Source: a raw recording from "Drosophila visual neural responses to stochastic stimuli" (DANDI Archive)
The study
The authors change ion channel expression in single cell types of the fly motion-detection circuit and ask how input timing sets the speed tuning of the direction-selective T4 (light edges) and T5 (dark edges) cells.

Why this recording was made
It is one of many, not chosen for its content. By its label (T4T5_GC6f_Slo) it is a genetic control: a female with the slo (slowpoke potassium channel) overexpression transgene but no target cell type. T4 and T5 in the optic lobe express GCaMP6f, brighter when calcium rises; two-photon, 930 nm. Left: fluorescence, fixed contrast. Right: change from baseline (dF/F against each pixel's 25th percentile in the clip), black -37.6%, white +438.7%, dim pixels damped. The clip covers 0 to 59.69 s, raw frames 1-780 of 12762, four averaged per frame (about 0.31 s, taking 13 Hz as correct; the series header says 3 Hz), so faster events are blurred. Visual stimuli were used, but their type and times here are not stored. Horizontal stripes or uniform flicker are probably stray stimulus light. Frames appear already motion-corrected, which can leave black margins and jumps; no bleaching correction. Scale unknown; view may be rotated or mirrored.

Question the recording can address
Where and when, if at all, does calcium change in T4 and T5 during the session's first minute?

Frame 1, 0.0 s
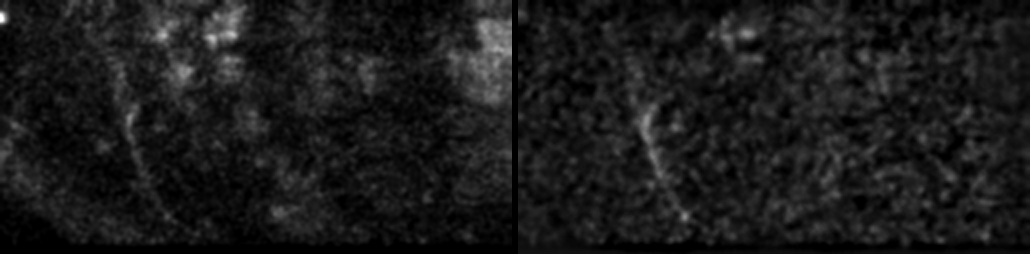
T4 and T5 neurons are the first strongly direction-selective cells in the fly's motion pathway. From other work, T4 gathers columnar inputs on dendrites in the medulla and T5 in the lobula. Each compares signals from neighbouring points in visual space that arrive with different delays, and both send axons to the lobula plate, where four layers represent four directions of motion. Depolarisation by preferred motion admits calcium, which GCaMP6f reports. Slowpoke is a calcium-activated potassium channel that helps shape membrane repolarisation; here its transgene has no target cell type, so the circuit should behave essentially normally and serve as a baseline for altered input timing.

At the start, most of the labelled tissue sits near its resting calcium level, with only noise-like variation in dF/F. The exceptions are one thin, curved neurite and, more weakly, a cluster of compact spots near its upper end, possibly axon terminals or other varicosities. Both exceed their own low baselines, so the neurite probably holds raised calcium, although later drift out of focus or bleaching could also make it look bright now. The brighter patch at the far edge shows little dF/F, suggesting dense labelling rather than activity. Neither T4 versus T5 identity nor the neuropil layer can be assigned from this view.

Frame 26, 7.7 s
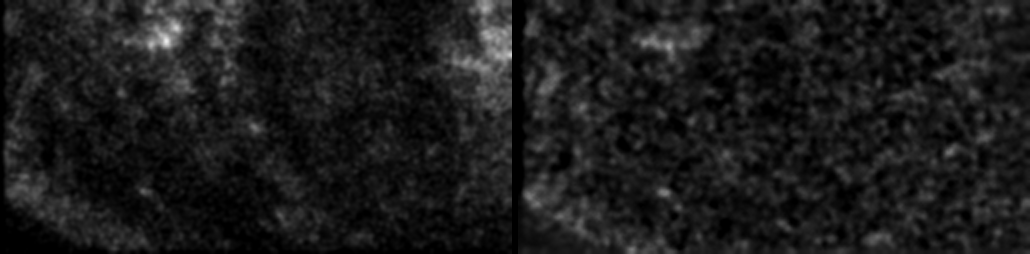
Many T4/T5 varicosities probably share a modest, slowly fading calcium rise early in this interval. Between 0.6 and 1.2 s, varicosities along the main row and in the neighbouring territory stood about 50 to 130% above baseline, and the terminal swelling of a beaded process at the lower end of the row reached nearly 200%. Most fell over the next few seconds, but the lowest swelling still held about 50% near 4 to 5 s and was close to rest by 5.8 s. The dense patch kept its brightness, so a general change of gain is unlikely. A rise this broad and slow looks less like one cell's response than like shared drive, perhaps the end of an earlier stimulus, although the brain settling into the focal plane as the recording began could contribute.

The curved neurite lost its signal by 1.2 s and was only faintly visible afterwards, too fast for bleaching; a calcium fall or a small focal shift remains possible.

By about 6 s the tissue was quiet. At 7.7 s the tissue border has shifted and fine structures have disappeared or changed together, so the new bright cluster in the upper arbor probably reflects brain movement into another plane, though added calcium cannot be excluded.

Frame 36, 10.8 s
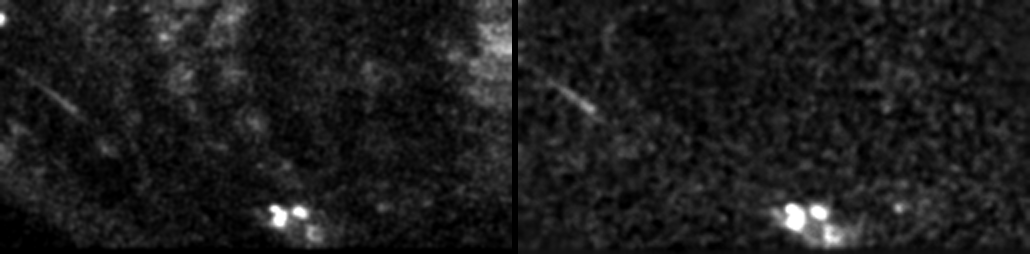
At 10.8 s a cluster of T4/T5 varicosities at the lower end of the main row, probably axon terminals, abruptly admits calcium, rising to more than 350% above a faint baseline within one frame, while a separate, straight neurite segment also lights up. The dense patch and neighbouring varicosities hold steady, so local calcium entry explains this jump best. Such sparse activity would fit cells sampling particular points in visual space, but spontaneous depolarisation remains possible.

Earlier events are less certain. By 8.3 s the tissue border and fine landmarks were back and the upper cluster seen at 7.7 s had gone, supporting a transient brain movement there. A curved neurite with a hooked, branching upper end then brightened along its length, peaked near 8.6 s and had largely faded by 9.8 s. However, the tissue margin brightened by about a third over the same seconds, just after the brain had moved, so the neurite may have slid into focus rather than gained calcium. Its course also differs from that of the neurite at the start, so it may be another fibre or the same one cut at a different depth. A patch near the dense region rose weakly at 9.8 to 10.2 s.

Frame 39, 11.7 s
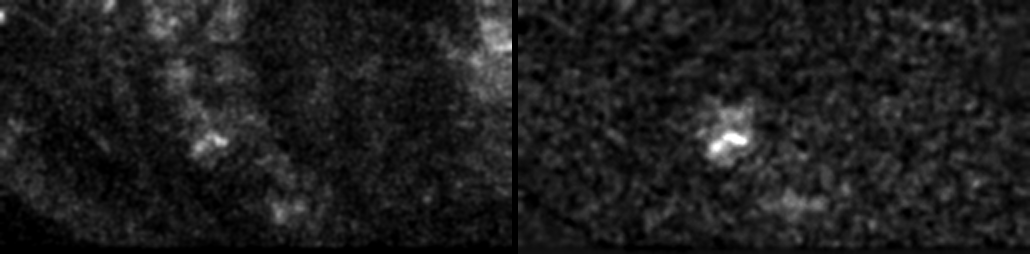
Calcium activity has passed from one group of T4/T5 varicosities to another. The first cluster peaked near 11.1 s, when signal filled the gaps between its swellings and a weaker, patchy rise appeared in a neighbouring territory. Both had fallen by 11.4 s, and by 11.7 s the first cluster was close to baseline. Such a fall within about 0.6 s suggests that influx stopped and calcium was quickly cleared or buffered, within what GCaMP6f can follow. The separate neurite segment faded even sooner.

As the first cluster declined, a second group farther up the arbor brightened weakly at 11.4 s and strongly by 11.7 s. The faint varicosities between the groups stayed near baseline and landmarks held position, so separately activated terminals fit better than a wave spreading along one process or a focal shift. A moving edge crossing the retinotopic map could produce this order, but so could independent stochastic or spontaneous inputs.

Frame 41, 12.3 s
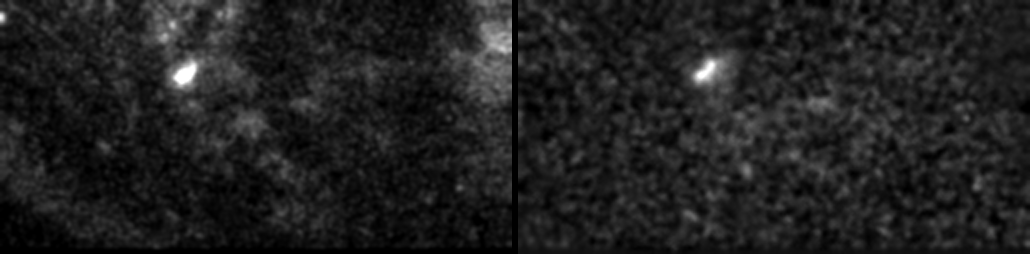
Calcium activity has moved on to a third T4/T5 site, farther up the same row of varicosities. The second group had collapsed to weak, patchy signal by 12.0 s and held only about a quarter of its peak at 12.3 s, nearly as fast a decline as in the first cluster, so its influx had probably been brief too. As it fell, a compact varicosity above it, faint at 11.7 s, rose abruptly; by 12.3 s its dF/F signal was stronger and longer, so calcium was probably still entering or spreading within that terminal.

Three sites have now peaked or risen in spatial order, roughly half a second apart, each dimming as the next brightened. That strengthens the idea of an edge sweeping across the retinotopic map and driving neighbouring columns in turn, though three steps cannot exclude chance ordering of independent inputs. The dense patch at the far edge stayed in place, so brain movement is an unlikely cause.

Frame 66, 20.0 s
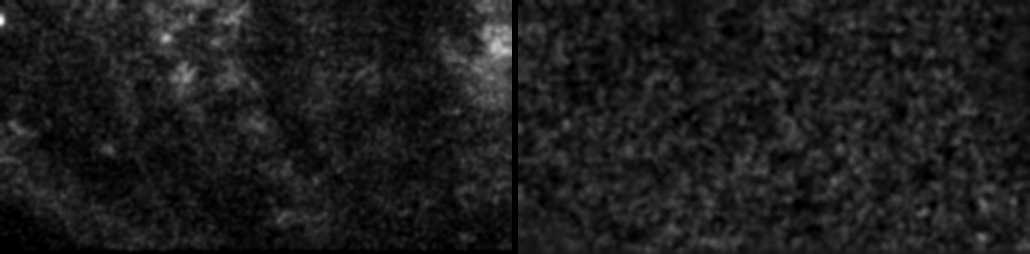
The T4/T5 terminals return to resting calcium after the sequence runs out of the top of the view. The third varicosity had lost most of its signal by 12.6 s, so its influx lasted no more than about a second. As it fell, a thin site directly above it, at the upper edge of the view, rose at 12.6 to 12.9 s, and at 13.5 s a terminal near the upper edge on an adjacent strand of the arbor was briefly active. This extends the ordered progression.

Stray stimulus light in the dark area outside the tissue also rose while the sequence ran, from about 10 to 14 s, and then stayed high. The screen therefore probably brightened progressively, as when a bright edge sweeps across it. From other work, T4 responds to brightening edges and T5 to darkening ones (PMC5582866), so T4 terminals are the likelier source, although the stimulus itself is not recorded.

From 14.8 to 20.0 s the varicosities show only noise-like dF/F while staying visible and in place, apart from a brief jolt of the brain at 17.2 s. Steady light without a moving edge would leave these motion detectors undriven.

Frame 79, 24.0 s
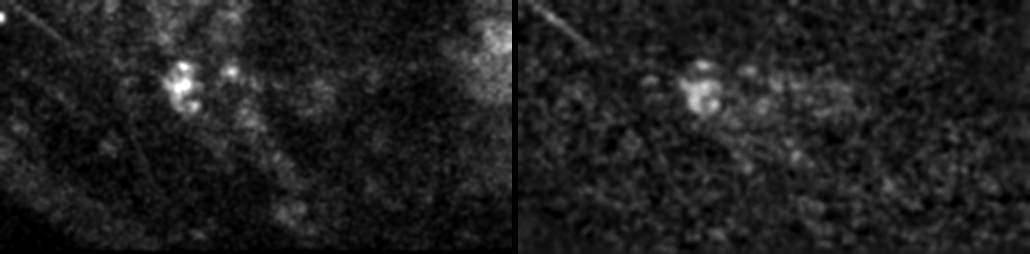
Another round of calcium transients is sweeping through the T4/T5 arbors after silence lasting until about 22.5 s. At 22.8 s a terminal chain at the lower margin lit up, and at 23.1 s it was joined by a stronger site in the neighbouring territory, which rose to over 400% above baseline. At 23.4 s the chain was fading while the neighbouring site stayed high and a weaker site rose farther up the main row. By 24.0 s these had lost most of their signal and a group of varicosities higher still had brightened, with weaker, diffuse rises beside it.

The thin neurites also took turns: one lit at 23.1 to 23.4 s, then a parallel segment, displaced in the same upward direction, at 24.0 s. Because the second is not a continuation of the first, this looks like neighbouring cells recruited in sequence rather than calcium spreading along one fibre.

A second upward sequence, 12 s after the first, strengthens the case for a repeated moving stimulus crossing the retinotopic map. Its lower chain and neighbouring site are not the cluster that dominated the first round, so partly different terminals are responding this time.

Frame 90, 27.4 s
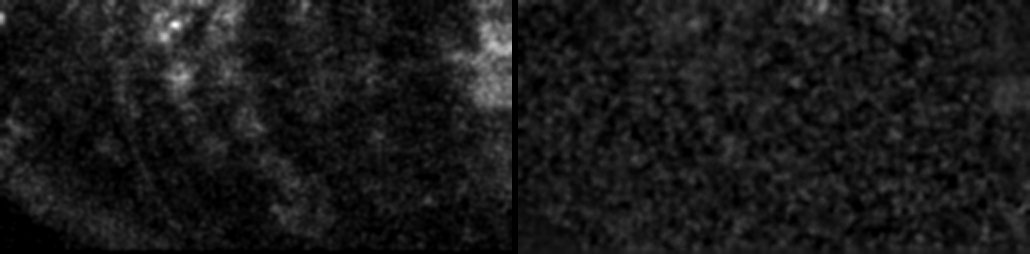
The T4/T5 arbors complete their second upward round of calcium transients, then relax slowly. A compact varicosity just above the group active at 24.0 s peaked at 24.3 s, and by 24.6 s terminals higher still had brightened in the main row and, strongly, in the neighbouring territory, where a branched group near the upper edge lit up. The two strips therefore advanced together, which favours a shared moving edge over independent spontaneous events.

Stray stimulus light outside the tissue fell from about 22 to 25 s, as this round ran, the reverse of the first round. The screen was probably being swept by a dark edge, so T5 terminals, which respond to darkening, are the likelier source this time (PMC5582866), and would explain why partly different sites responded to the same upward order.

Recovery is slower than after the first round: the most active upper varicosities still stand about 100% above baseline near 26.5 s and reach rest only by about 27 s. Lingering calcium could explain this, but the dense patch's outline also changed from 24.3 s, so a slight focal shift may contribute. A thin neurite shows weak signal at 24.9 to 25.2 s along the course of the fibre that was bright at 23.4 s, so it is probably the same fibre, not a cell with another preference.

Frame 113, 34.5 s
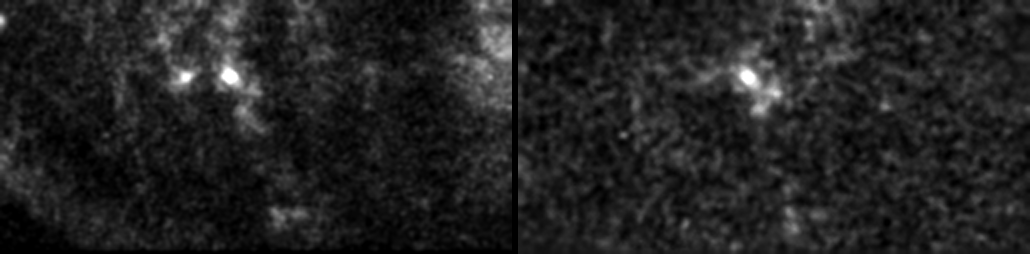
A third round of calcium entry begins at 33.8 s, this time from the upper edge of the T4/T5 arbors. Terminals at the upper margin of both the main row and the neighbouring territory jumped to well over 200% above baseline at 33.8 s and were still active at 34.2 s. By 34.5 s they had faded and one compact varicosity well below them in the main row had risen to over 400%, with weaker rises in the swellings just below it and in a varicosity of the adjacent strand. Activity is therefore moving down the arbor, opposite to the first two rounds, and in both strips at once. The onset comes 11 s after that of the second round. The dense patch brightened by only about a tenth, so local influx explains these large, selective changes better than a focal shift.

Before this, the varicosities were at rest from about 27.5 to 33.5 s. Thin processes did brighten: a kinked neurite at 28.9 s, a hooked one at 31.7 to 33 s with the course seen at 8.6 s, and a process at the upper margin near 28 and 32 s. The tissue margin brightened strongly near 28 s and again at 32 to 33 s, so brain movement into another plane is the likelier explanation for these, although a calcium rise cannot be excluded.

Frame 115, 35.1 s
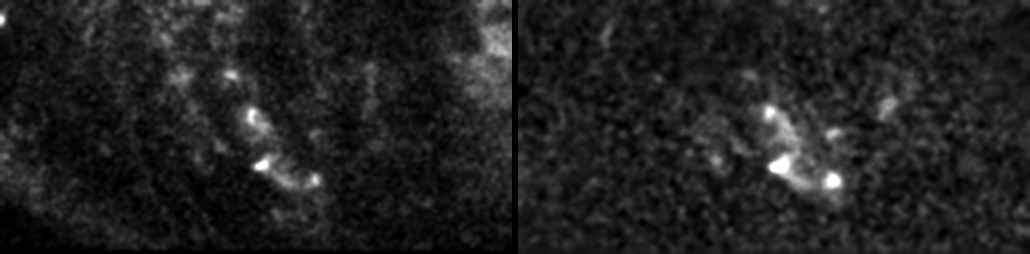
The third round of calcium transients runs on down the T4/T5 arbor. The compact varicosity active at 34.5 s weakened by 34.8 s as the swellings below it, only slightly raised before, brightened with diffuse signal around them. By 35.1 s the first site held about a quarter of its peak, the middle group was beginning to decline, and two lower varicosities, barely visible earlier, had risen strongly along with the thin process joining them, perhaps parts of one axon. In the neighbouring territory a compact site peaked at 34.8 s, above 300%, and a smaller one lower down followed at 35.1 s, so that strip is advancing downward too.

The dense patch stays put during this handover, so calcium entry in successive terminals fits better than movement. An edge moving the opposite way across the retinotopic map is the likely drive. In the upper arbor the terminals used now lie on a strand beside the one that carried the two upward rounds. From other work, T4 and T5 cells preferring opposite vertical directions end in adjacent lobula plate layers (PMC5582866), so the two strands may be such layers, though the orientation of this view is unknown.

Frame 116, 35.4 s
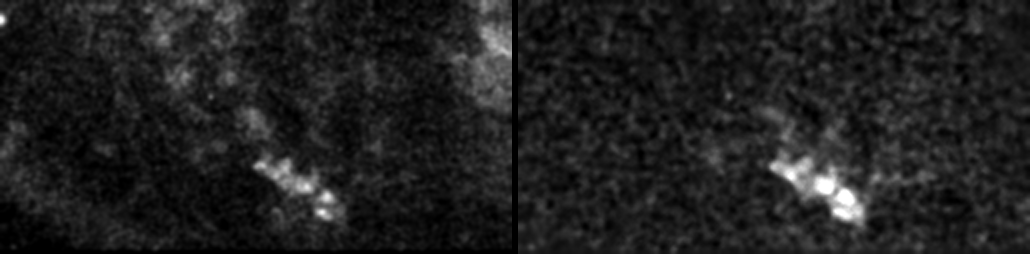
The downward round of calcium entry has reached the next group of T4/T5 varicosities. At least three swellings at the lower end of the row are now strongly above baseline, two of them below the sites active at 35.1 s. The upper varicosity of that earlier pair has weakened but is not yet at rest, and the middle group farther up has lost about two thirds of its signal. Activity therefore spans several swellings at once, as expected if an edge excites neighbouring columns with overlapping responses, though averaging also blurs their order.

The dense patch and resting varicosities hold position, so focal movement is unlikely to explain this selective handover. However, the process linking the earlier pair has given way to a differently arranged chain, which weakens my suggestion that the pair belonged to one axon; intermingled terminals of several cells are probably involved. The neighbouring territory, which had responded at its upper edge at 33.8 s and lower down at 34.8 to 35.1 s, has now fallen quiet without a further step, so fewer of its terminals were in the path of the probable edge or in focus.

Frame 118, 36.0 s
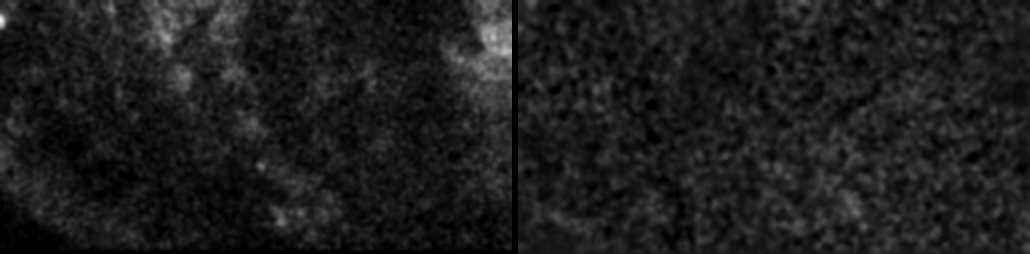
The T4/T5 varicosities at the lower end of the row have cleared their calcium, ending the downward round within this view. By 35.7 s the whole chain had fallen steeply; only the lowest swellings stayed clearly above baseline, with a weaker remnant in those above. By 36.0 s little more than a faint trace was left at the lowest site. The last sites recruited were also the last to fade, which fits drive moving down the row, although they were also among the brightest at 35.4 s. Influx probably stopped abruptly, leaving buffering and extrusion to restore near-rest within about 0.6 s. This resembles the first round and lacks the slow tail left by the second.

The dense patch and tissue margin changed slightly, so a small focal shift may have hastened the apparent fall. However, resting varicosities farther up remain visible, so focus loss alone is unlikely. No new site lights up, suggesting that the probable edge has left the receptive fields of the cells in view.

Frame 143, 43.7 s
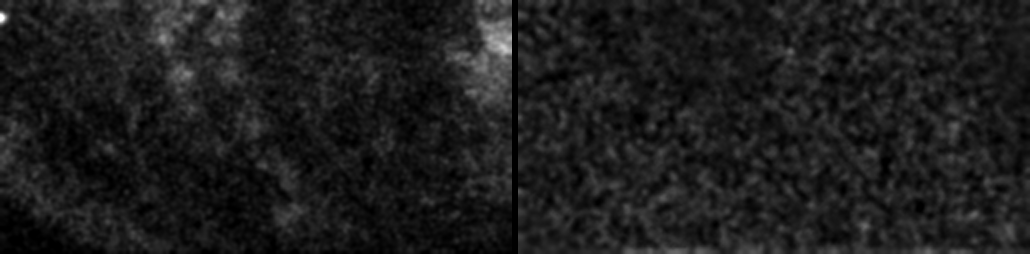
The T4/T5 terminals stay at resting calcium throughout this interval. The faint remnant at the lowest site was gone by 37.2 s, and afterwards dF/F shows only noise-like variation. The row of varicosities and the dense patch remain visible and in place, so the quiet reflects missing calcium entry rather than lost focus. A weak strip along the lower margin at 43.7 s follows the image border rather than any arbor, so it is probably a motion-correction or stray-light effect.

Stray stimulus light outside the tissue rose around the third round, from about 33 to 37 s, and has stayed high since, as it did after the first. The third round was therefore probably driven by a bright edge too, and these direction-selective cells are silent on a steadily bright screen, which argues that they need motion rather than light.

The rounds began near 10.8, 22.8 and 33.8 s, so activity appears to come in brief bouts about 11 to 12 s apart. Stimulus sweeps separated by steady light or darkness would explain that better than steady spontaneous firing. If the rhythm holds, calcium should rise again near 45 to 46 s.

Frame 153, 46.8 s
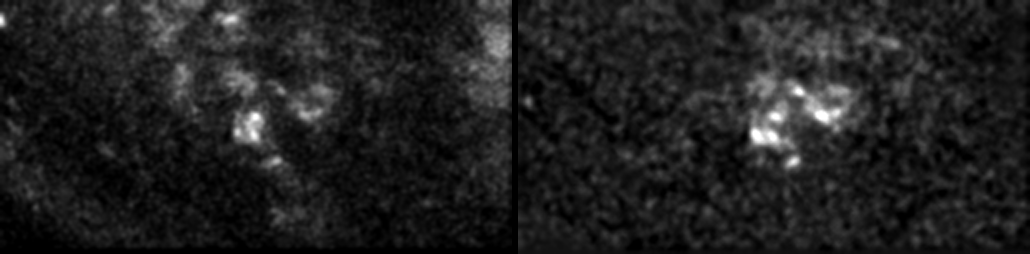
The T4/T5 arbors begin a fourth round of calcium transients after resting until 45.5 s, close to the time the rhythm predicted and 12 s after the third. A terminal near the upper margin rose strongly by 45.8 s and was still bright at 46.2 s, when a branched group in the neighbouring territory joined it. By 46.8 s both had dropped to weak, diffuse signal, and calcium had risen in varicosities well below them in both territories.

The dense patch and resting varicosities stay in place, so local calcium entry explains this better than movement. The round runs downward, like the third, probably because an edge is again crossing the retinotopic map in that direction, and the two territories advance nearly together. Stray stimulus light outside the tissue is falling, as in the second round, so a dark edge is likelier this time, and with it T5 terminals.

The branched group was also active in the second, upward round. It may contain intermingled terminals with opposite preferences, or cells tuned to another axis that respond weakly to both; in the upper main row, by contrast, upward and downward rounds largely used adjacent strands.

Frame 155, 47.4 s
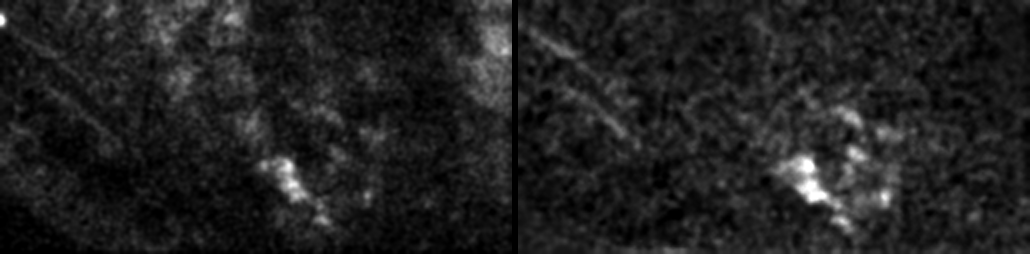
The fourth round of calcium entry continues down both T4/T5 territories. In the main row, the varicosities active at 46.8 s had weakened by 47.1 s, when an arc-shaped terminal below them peaked. By 47.4 s this terminal was still high, the swelling under it had risen from weak to strong, and a lower one had joined. The neighbouring territory followed more weakly: its upper branches faded as spots farther down brightened, the lowest nearly level with the main row's front. This parallel advance supports one edge driving neighbouring columns, with overlapping responses.

Two thin, parallel neurites away from the terminals have also gained signal along most of their visible lengths, the upper one faintly from 47.1 s. They are probably fibres of separate cells carrying calcium, perhaps admitted through voltage-gated channels. A slight focal shift could contribute, but the dense patch and resting varicosities stay in place. Their link to the active terminals cannot be traced.

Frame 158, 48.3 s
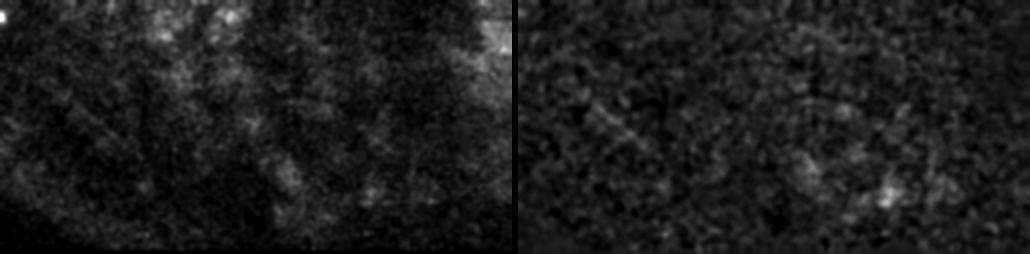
The fourth round of calcium entry is ending, and one terminal outlasts the rest. In the main row, the arc-shaped terminal and the swellings below it had lost much of their signal by 47.7 s and kept only a diffuse remnant at 48.0 s, so influx there had probably stopped. Meanwhile the lowest varicosity in the neighbouring territory, modest at 47.4 s, reached about 400% at 47.7 to 48.0 s and was fading by 48.3 s. It responds as strongly as the main row but slightly later, as expected if its cell views a point the probable edge reaches later. A varicosity at this same place was among the first to respond in the second, upward round, so its timing reverses with the direction of travel, as position in a retinotopic map predicts; either it answers both directions or two terminals overlap here.

The two thin neurites also separate in time: the upper one was nearly back to baseline by 47.7 s, just as the lower one peaked, before fading by 48.3 s. In the upward round the lower fibre led and a parallel one above it followed, so their order has reversed too, which supports separate cells viewing neighbouring points. Fine streaks appearing in the upper arbor suggest a slight focal shift, which may have shortened the lower neurite at 48.0 s but cannot easily explain the selective varicosity peak.

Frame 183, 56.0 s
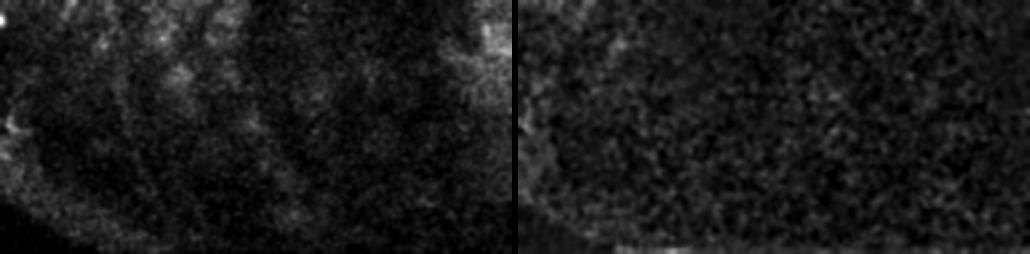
The T4/T5 terminals finish the fourth round and relax slowly to rest. Varicosities near the upper margin of the main row and the late site in the neighbouring territory still held roughly 80 to 170% above baseline at 49.5 to 50.8 s, with weaker signal lower in the row, and reached rest only by about 52 s. This slow tail resembles the one after the second round and follows the other fall in stray stimulus light. Lingering calcium after a dark edge would explain both, although a small focal change cannot be excluded.

At 52.3 s a long, kinked neurite was strongly above baseline along most of its length, together with a bright process at the upper margin, and both had faded by 53.5 s. Its course resembles that of the neurite seen at 28.9 s and, probably, at the start. The tissue margin had brightened sharply between 51.4 and 52.0 s, as it did near 28 s, so a shift that brings these fibres into focus is at least as likely as calcium entry. The neurite therefore cannot be counted as a cell firing on its own while the terminals are silent.

At 56.0 s the tissue margin and dense patch have changed together, so the weak signal along that margin is probably movement.

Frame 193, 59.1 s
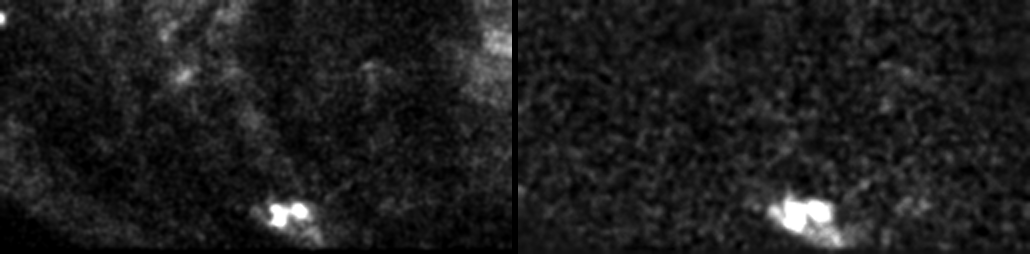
The lowest T4/T5 varicosities in the main row have abruptly admitted calcium, opening a fifth round. They sat at faint resting fluorescence at 58.5 s, were clearly above baseline at 58.8 s, and by 59.1 s two adjoining swellings stood over 400% above it, with weaker signal trailing below them. The swellings higher in the row and the dense patch stay in place without comparable change, so local influx explains this better than movement. The onset comes 13 s after that of the fourth round and 48 s after the first. The active swellings match the cluster that opened the first round, in place and shape, so the same terminals have probably been driven again. This would suit a repeat of that upward stimulus, but no handover is visible yet to show direction.

Before this, the curved neurite with the hooked, branching upper end regained modest signal at 56.3 to 57.2 s and lost most of it by 57.5 s. The tissue margin brightened and faded with it and the brain jolted at 57.5 s, so a focal shift may account for much of that change; a weak calcium rise remains possible.

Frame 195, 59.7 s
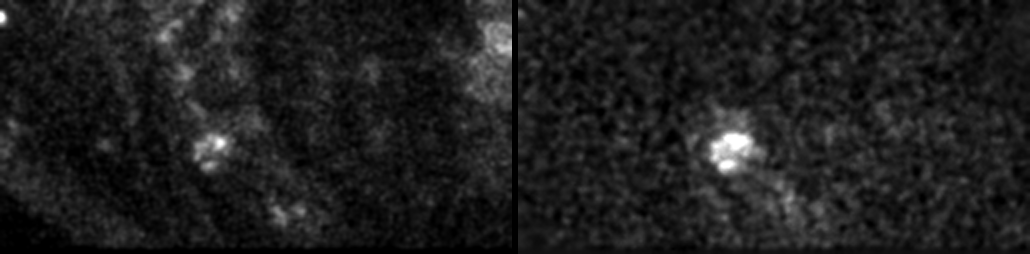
The fifth round of calcium entry is moving up the T4/T5 row, confirming the upward direction that 59.1 s only hinted at. By 59.4 s the two lowest swellings had partly dimmed while a short branch on their upper side stayed bright, and a compact varicosity well above them began to rise. By 59.7 s the lowest site kept only a faint trace, whereas the upper site had grown into a ring of several bright swellings with weak, diffuse signal above it, perhaps the next terminals being recruited. The two sites overlap in time but have little signal between them, and the dense patch stays in place, so separate terminals driven in turn fit better than one spreading wave or a focal shift. The neighbouring territory shows no clear rise.

These are closely the sites of 11.1 to 11.7 s, in the same order and with the same 0.6 s step. Such a precise replay 48 s later is hard to reconcile with chance ordering of spontaneous inputs and points to a repeated stimulus driving a fixed set of cells. Stray light outside the tissue has begun to rise, as in the first round, so a bright edge and T4 terminals are likely.

Across this minute, calcium rose in brief rounds 11 to 13 s apart: two upward, two downward, now upward again, with light probably rising in the first, third and fifth and falling in the others.

